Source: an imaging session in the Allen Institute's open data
# Where the eye rests decides which cells respond: an hour in mouse visual cortex

For two and a half minutes a mouse watched the same twelve pictures cycle past. One group of neurons in its visual cortex answered them for half a minute, fell quiet, and gave way to another. Nearly a minute later the first group came back. The pictures had not changed and the mouse was not running. Its eye had jumped about 10° sideways, stayed mostly on that side, and later jumped back.

This mouse held its eye in widely different positions for tens of seconds at a time, which turned a routine survey into a natural experiment. It shows how closely this part of cortex is tied to the retina, and it reveals a few cells that follow eye position even on a blank screen. The mouse also ran in one long bout, so the same circuit can be seen in two very different states.

## The circuit and the experiment

Primary visual cortex (V1) holds a map of the visual field. Signals from the eye pass through the thalamus and arrive mainly in layer 4, which drives layer 2/3 above it. Each excitatory cell responds to a small region, its receptive field, and often prefers edges of one orientation.

This session, from the Allen Institute's V1 Deep Dive, covers six planes 242 to 322 µm below the surface, probably lower layer 2/3 near the top of layer 4. The animal was a five-month-old male, head-fixed on a wheel, with no task. Its excitatory neurons made the calcium indicator GCaMP6s, which brightens when a cell fires, and were imaged six times a second. Many cells appeared in more than one plane, so 2,098 outlines came down to about 1,400 neurons. Cell responses below exclude the glow of the neuropil, the mesh of axons and dendrites between cell bodies.

In separate blocks, the screen showed small flashed squares, natural pictures, a repeated film, five minutes of grey, and drifting gratings that either filled the screen or were confined to a 30° patch. The tissue began to respond within about a tenth of a second of grating onset. In all, 29% of cells were tuned to the patch, 19% to the full-screen grating, and 42% followed the film reliably.

The mouse sat still for 33 minutes, ran for nearly 17 at a median 21 cm/s, and sat still again. While still, it made about three rapid eye movements, or saccades, a minute, typically of 10°. It spent three quarters of that time in holds longer than 20 seconds, and its horizontal gaze ranged over about 21°. These angles are approximate, because they are scaled from the displacement of the receptive fields themselves.

## Receptive fields travel with the eye

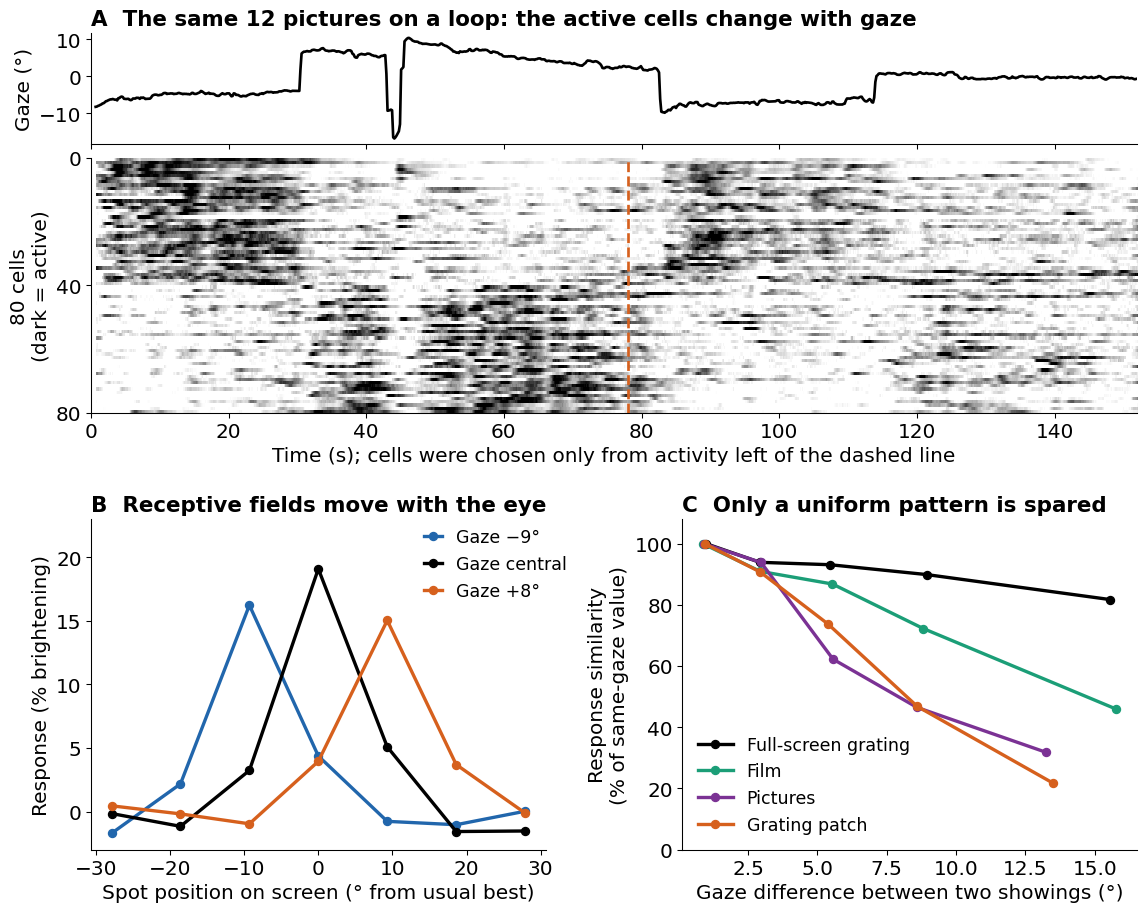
The cells' receptive fields were small, and they moved across the screen with the eye (panel B). With the eye central, a cell with a clear field brightened by 19% on average when a square appeared at its best position, and by only 3 to 5% one square, about 9°, to either side. When the eye turned, the neighbouring square became the best one. The response at the old position fell to about 4%.

Fixed to the screen, clear receptive fields appeared in 168 cells. Allowed to move with the eye, they appeared in 271, or 19% of the population. Eye positions taken from the wrong moments gave only 104 to 115. The relation between eye position and displacement was nearly the same in two blocks twenty minutes apart.

This is what wiring from the retina predicts, but its size matters. The map advanced about 7° horizontally for every 100 µm of cortex. An ordinary saccade therefore slid the image roughly 150 µm across the tissue, onto different neurons.

## A large gaze shift changes the response more than half an hour does

During the picture loop, cell groups exchanged places within seconds of a saccade (panel A). Of the 100 most active cells at one gaze position, only 37 remained in the top 100 after the eye had moved 10°. When the eye returned to within about 2° of its starting point, 55 were back. The pattern of activity at the first position identified the pictures 71% of the time on that return, but only 26% of the time at the other position. Chance was 8%.

The same held for other stimuli with spatial structure (panel C). Similarity here is the correlation between the population's responses to two showings of one stimulus. As the difference in gaze grew from under 2° to over 11°, similarity fell from 0.18 to 0.06 for a larger set of pictures, from 0.24 to 0.11 for the film, and from 0.39 to 0.09 for the grating patch.

Full-screen gratings were the exception. Their similarity fell only from 0.44 to 0.36, and that decline was no greater than chance once running and elapsed time were allowed for. A grating that fills the screen looks much the same wherever the eye points. If saccades had disturbed the code by arousing the animal or moving the brain, these responses should have suffered too. The likely mechanism is simply that a different part of the image falls on each receptive field.

Time mattered too, but less. With gaze matched, early showings of the film had a similarity of 0.37. This fell to 0.22 across roughly half an hour and the whole run, whereas a gaze difference of over 11° cut it to 0.12 within minutes. The late showings agreed no better with each other, also at 0.22, so the cells had become less repeatable, perhaps through a change of state.

The film also steered the eye. Slow drifts spanning about 11° recurred at the same scenes, with a correlation of 0.76 between early and late showings, probably because the eye reflexively follows image motion. Part of a repeatable film response may thus rest on repeatable eye movement.

Other work has found that film responses drift over weeks while grating responses stay stable, and that eye movements did not explain it (Marks and Goard, 2021). This session says nothing about weeks. It does show that gaze alone can produce a similar contrast within minutes.

## A few cells follow eye position on a blank screen

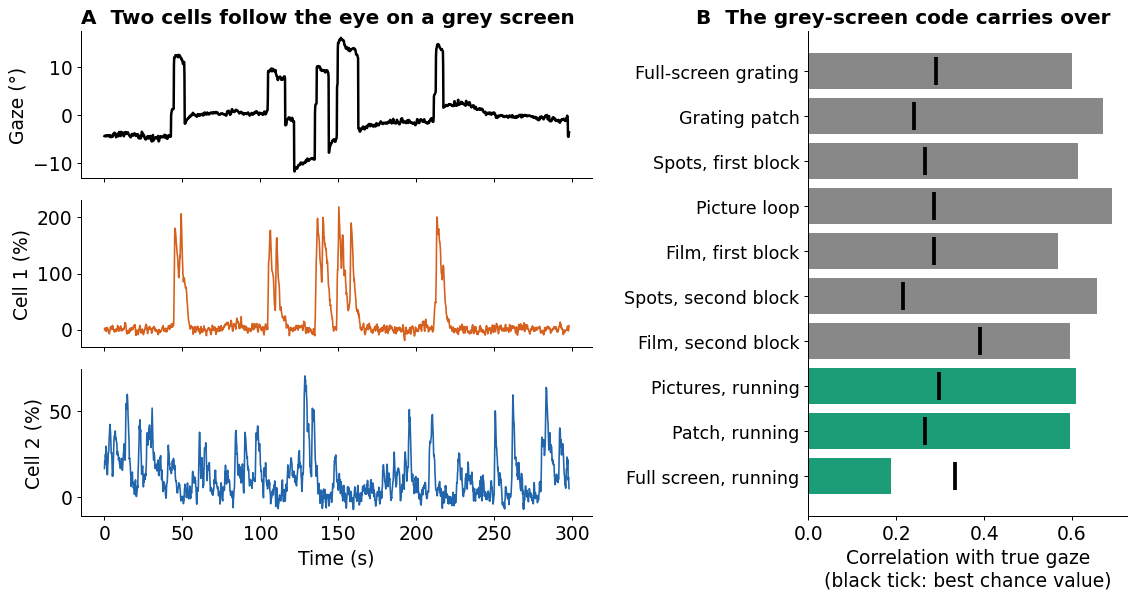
If the cells only relayed the image, gaze should matter little on a uniform grey screen. Yet it did matter. The cell shown in orange was silent until the eye turned far to one side, and then roughly tripled its brightness, on all five occasions. The cell in blue was more active when the eye pointed the other way. Together the population tracked gaze through held-out stretches of grey with a correlation of 0.75, almost entirely by marking those five excursions.

The same cells kept their meaning when stimuli appeared. A weighting of cells learned on grey alone followed gaze in nine of the ten other blocks, with correlations of 0.57 to 0.69, against at most 0.39 for mismatched times. It failed during full-screen gratings with running. Under stimulation the signal was also faint, recovering only a tenth to a quarter of the true size of each movement.

A small minority carried most of it. Across the still periods, with or without a stimulus, 47 cells, or 3%, had an average correlation with gaze beyond 0.2 on a timescale of a few seconds, where chance gave at most two. They split evenly, 24 for one side and 23 for the other, and lay in all six planes. Twenty cells picked on grey did nearly as well as the whole population, averaging 0.55 in the other still blocks.

The signal outlasted the movement: 10 to 15 seconds after a saccade, it retained about four fifths of its early size. About half the saccades came with a twitch of the wheel, but the signal persisted well away from these twitches. It was present in large calcium transients. A shift of focus is an unlikely cause, since that should brighten a cell in one plane and dim it in the next. Of 33 strongly gaze-related pairs of outlines stacked in adjacent planes, 31 changed in the same direction.

Mouse V1 is known to receive a non-visual signal about saccade direction from the pulvinar, a higher-order part of the thalamus (Miura and Scanziani, 2022). My guess is that the cells here receive a sustained counterpart, from eye-movement commands or from the eye muscles. Such a signal could help later areas place a retinal image relative to the head. But the mouse was never tested in darkness. The edge of the monitor also moves on the retina with every saccade, and head-fixed mice try to turn their heads when they shift gaze (Zahler and colleagues, 2021). Either could supply the signal.

## The still cortex bursts

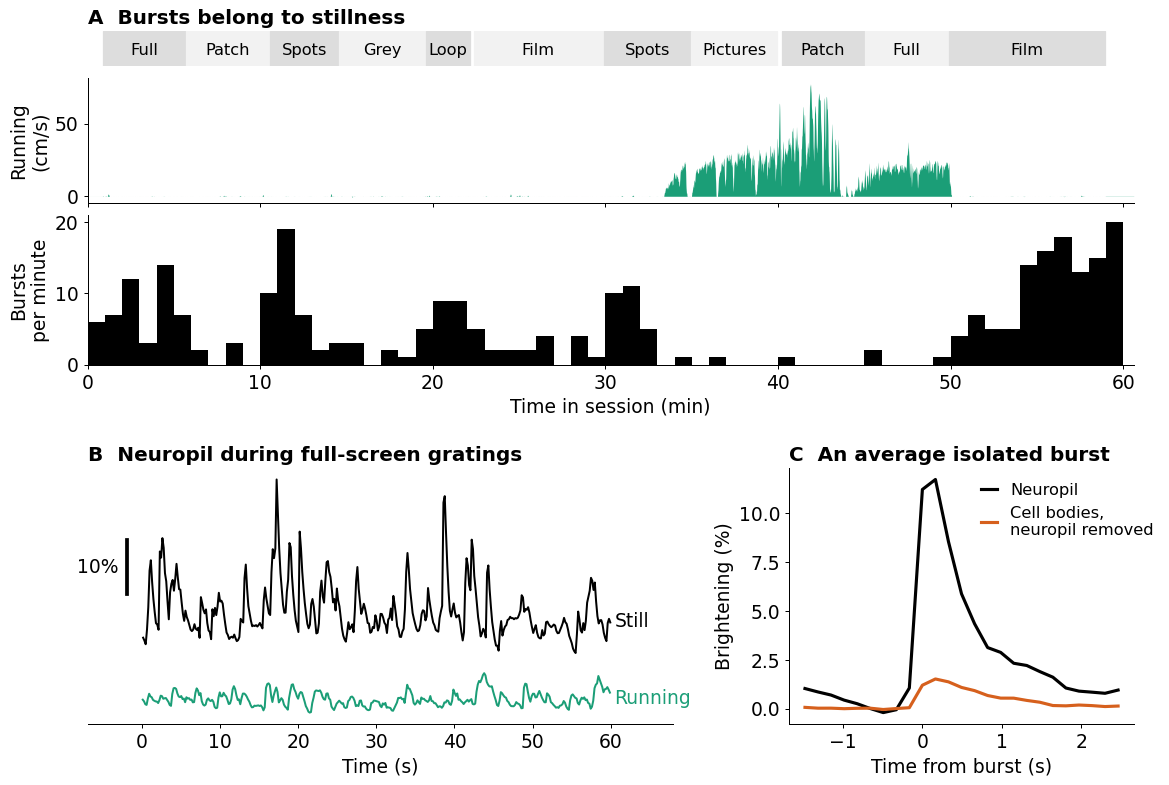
While the mouse sat still, the whole imaged field flashed from time to time. In these bursts the neuropil brightened by at least 8%, typically 11%, within a third of a second, and faded over about a second. They came in clusters, with 65% of intervals shorter than five seconds.

There were 296 bursts in 45 minutes of stillness and five in 15 minutes of running. Three of those five coincided with the start of a new stimulus block. Bursts returned about 15 seconds after the run ended. Stillness did not guarantee them, since the still cortex several times went about a minute or more without one. The same film was accompanied by 11 bursts a minute after the run, against about two before it. They probably follow an internal state, but pupil size could not be measured to confirm this.

Few cell bodies responded strongly to any one burst. In an isolated burst the neuropil rose by 12% and the average cell by 1.5% beyond its surroundings (panel C), or by 4 to 5% if only seven tenths of the glow is discounted. A few per cent of cells showed a clear jump in a typical burst, against about 1% at other times, and much the same cells were favoured early and late in the session. This imbalance is not peculiar to bursts. The onset of the grating patch raised the neuropil by 4% and the average cell by only 0.1% beyond it.

Bursts accompanied a rise in shared variability. Under full-screen gratings, the trial-to-trial correlation between cells was 0.045 in stillness and 0.002 during running, and leaving out burst trials halved the first figure. Under the patch, when bursts were rare, it was only 0.003 to 0.004 in either state. The visual message largely survived the bursts. The population identified the moment in the two-minute film, to within a second, about 76% of the time both with and without one.

The likeliest explanation is the synchronised activity of a quiet or drowsy cortex, with the neuropil summing small contributions from many cells, near and far. Bursts were rarer on grey, at two a minute, than under full-screen gratings, at eight to ten, but the stimulus cannot be separated here from slow changes of state. Some mouse lines that express this family of indicators have epilepsy-like events, which can show mainly in the neuropil, although they are usually weak or absent in visual cortex (Steinmetz and colleagues, 2017). Without an electrical recording, that possibility stays open.

## The surround suppresses responses, still or running

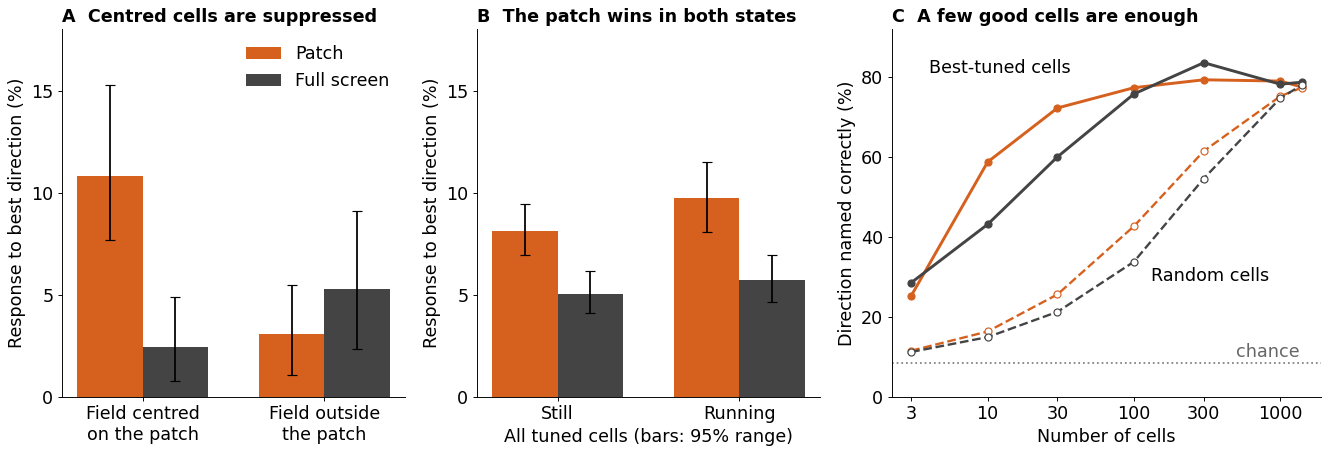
More stimulus gave less response. Among the 539 cells tuned to either grating, the full screen evoked only 57% as much as the patch. This is surround suppression, and its apparent strength depended on where a cell looked (panel A). In about 40 tuned cells with receptive fields within 10° of the patch centre, the full screen evoked just 22% of the patch response. In about 25 cells whose fields lay outside the patch, it evoked 163%. The population average therefore understates the suppression of a well-centred cell.

Suppression tended to ease with depth. The full-screen response was 41% of the patch response in the upper two planes, 59% in the middle two and 67% in the lowest two, although the trend among single cells was weak. Other work attributes much of the surround in layer 2/3 to somatostatin inhibitory neurons, which pool excitation from neighbouring cortex (Adesnik and colleagues, 2012). A weakening of that influence towards layer 4 would fit, but no inhibitory cells were recorded here.

Responses to flashed squares rose by about 50% when the mouse started running partway through a block, which argues against a slow change in the recording. Grating responses, compared between blocks more than half an hour apart, changed less (panel B). The average response to the patch at each cell's best direction was about a fifth larger during running, and the full-screen response showed no dependable rise.

Running has been reported to weaken surround suppression markedly (Ayaz and colleagues, 2013). No such weakening appeared in this population as a whole. The ratio of full-screen to patch response was about 0.6 in both states, with an uncertainty of about 0.2 on the difference. In the well-centred cells, which are the better test, it rose from about 0.15 to 0.35, but too uncertainly to count as a change. Suppression thus survived running, and one bout with two stimulus sizes cannot settle whether it eased.

## A few dozen intermingled cells are enough to signal direction

Most cells were poor witnesses to a single grating, but a few were very good (panel C). Ten randomly chosen cells named the patch's direction, out of twelve, on about 15% of held-out trials. One hundred reached about 40%, three hundred about 60%, and the whole population 76%. Yet the ten best-tuned cells, chosen on other trials, reached 59%, and the best thirty 72%. They were not indispensable, since the remaining cells together did as well. Full-screen gratings were named about as accurately by the whole population despite their weaker responses, perhaps because they depended so little on gaze.

The code kept its form across conditions. Cells tuned to both gratings preferred nearly the same orientation in each, differing by a median of 8°. The pattern learned from patches in stillness identified full-screen directions during running on 56% of trials. Size and state changed the strength of the responses more than their meaning.

Neighbours had no special likeness. Preferred orientations differed by about 45°, the value expected by chance, at every separation from 25 µm to more than 300 µm. The similarity of film responses was equally flat, near 0.03. Only cells within about 15 µm were clearly more alike, and there light from one can leak into the other. The orderly map of position thus sits on top of a fine mixture of preferences, as is usual in rodents, and each small region of the visual field has cells for many orientations.

## Activity on grey is a faint echo of vision

On the grey screen, activity was concentrated in a stable minority. The busiest 5% of cells in the first half remained nearly five times as active as the rest in the second half. They were roughly 40 to 70% less active under every stimulus. The reverse also held: the busiest cells under squares, gratings or the film were 30 to 80% less active on grey. Each condition, blank or not, had its own most active cells.

Pairs of cells were almost independent on grey once the shared neuropil was removed, with a mean correlation of 0.004 that did not fall with horizontal distance beyond 25 µm. Pairs with closely matched grating tuning reached 0.007, against 0.003 for dissimilar pairs, and film preferences showed the same trend. The grating relation exceeded every shuffle, but it accounted for well under 1% of the variation among pairs.

Weak preferential connections or shared inputs between similarly tuned cells could leave such a trace. Five minutes of noisy signal will underestimate it. Even so, these cells showed no strong replay of their visual groupings on the grey screen.

## What this session adds

In this one mouse, part of what looked like unreliable responding had an identifiable cause. Gaze selected which cells received a given piece of the image. Running went with stronger responses to small stimuli and an almost complete absence of bursts. Beneath both, orientation preferences changed little over the hour, although film responses became less repeatable. The result most in need of a further test is the small group of eye-position cells. Recording them in complete darkness would show whether they learn where the eye points from the image or from the rest of the brain.

